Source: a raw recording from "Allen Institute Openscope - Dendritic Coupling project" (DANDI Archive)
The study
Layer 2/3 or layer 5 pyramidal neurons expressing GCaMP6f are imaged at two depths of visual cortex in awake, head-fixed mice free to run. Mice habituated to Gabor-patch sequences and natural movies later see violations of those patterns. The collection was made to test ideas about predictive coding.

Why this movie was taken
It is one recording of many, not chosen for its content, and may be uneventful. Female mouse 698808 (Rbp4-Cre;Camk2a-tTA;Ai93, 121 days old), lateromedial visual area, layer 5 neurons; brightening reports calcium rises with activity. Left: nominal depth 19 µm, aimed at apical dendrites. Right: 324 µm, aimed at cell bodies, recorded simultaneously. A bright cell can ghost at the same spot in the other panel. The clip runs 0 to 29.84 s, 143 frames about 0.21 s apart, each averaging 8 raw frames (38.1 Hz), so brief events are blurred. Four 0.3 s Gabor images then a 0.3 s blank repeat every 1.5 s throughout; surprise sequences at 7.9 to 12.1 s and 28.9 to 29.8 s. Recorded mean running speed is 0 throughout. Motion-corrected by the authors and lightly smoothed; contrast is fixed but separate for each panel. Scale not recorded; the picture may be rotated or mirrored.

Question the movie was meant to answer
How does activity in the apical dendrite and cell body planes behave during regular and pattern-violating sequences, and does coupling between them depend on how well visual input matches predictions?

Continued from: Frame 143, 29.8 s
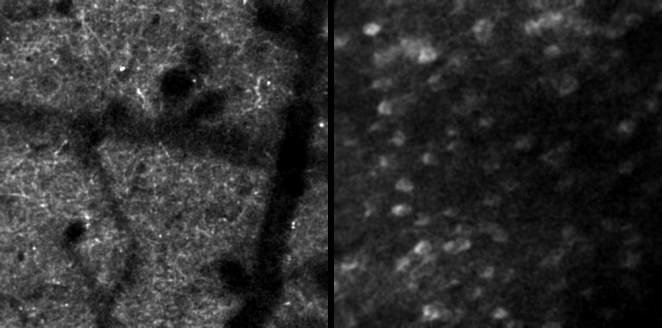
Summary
Layer 5 pyramidal neurons carry spikes from deep somata into basal dendrites and apical tufts, where calcium channels and synaptic input can produce further calcium entry. In this stationary mouse, somata mostly fired sparse, staggered bursts while their neighbours stayed steady. Examples include a lower-edge cell that burst at 3.4, 5.0 and 6.5 s, an upper-edge cell at 7.6 and 8.8 s, one at 13.9 s, one in the dim region at 15.1 s and two together at 25.0 s. The strongest bursts lit radiating dendrites, probably through back-propagating spikes; these faded before their somata.

Tuft branches showed brief events of their own, most convincingly at 10.1, 10.7, 18.1, 23.7 and 25.0 s, when vessels and most stable tuft structures changed little. The widest, at 23.7 s, lit many branches at once, and several of them also fire together in another recording of this mouse, so they probably belong to one arbor. Rows of puncta behaved differently, staying bright for a second or more. No population-wide surge accompanied either surprise period.

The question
The movie answers the first part partly and the second not at all. Both planes show sparse, brief activity during regular sequences, and deep calcium events began about as often during the first surprise run as outside it. Activity in the two planes coincided more than expected when one plane was shifted in time. The best pair is a short deep-plane neurite and a set of tuft branches that rose together at 10.7 and 11.1 s; some of the same branches light with it on two other days, including during regular sequences, so this coupling does not need a violation. Conversely, bursts at 13.9 and 15.1 s had no tuft counterpart beyond faint ghosts. That fits V1 work in which most tuft events are shared with the soma while about 40% of somatic events fade before the tuft [PMC6974354], though parents may also lie outside the view. No tuft branch could be traced to a soma. Only one run of surprise sequences is complete, and its strongest cell began firing before it, at 7.6 s.

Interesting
1. The lower-edge cell burst at 3.4, 5.0 and 6.5 s, matching the 1.5 s sequence period, then fell silent. It may respond to one image in the sequence and then adapt, but three events in one cell could be chance, and the population as a whole showed no such locking. Confidence in the timing is high, in a visual cause low. Averaging this cell over many sequences would decide.

2. Three tapering neurites in the lower group, at 2.7, 21.4 and 25.0 s, look like one process re-firing but lie on separate lines; the last two join different cell bodies. Parallel dendrites of neighbouring cells are the likeliest explanation. I am confident that they differ, less so about the first one's parent. A structural stack would settle it.

3. A row of tuft puncta lit at about 22.1 to 24.6 s and again from 26.9 s, outlasting dendritic flares that vanish in a few tenths of a second. Boutons on a repeatedly firing axon, clustered spine input or dendritic varicosities could explain them. Confidence in a local, repeated event is good, in identity low. Sparse labelling and glutamate imaging would help.

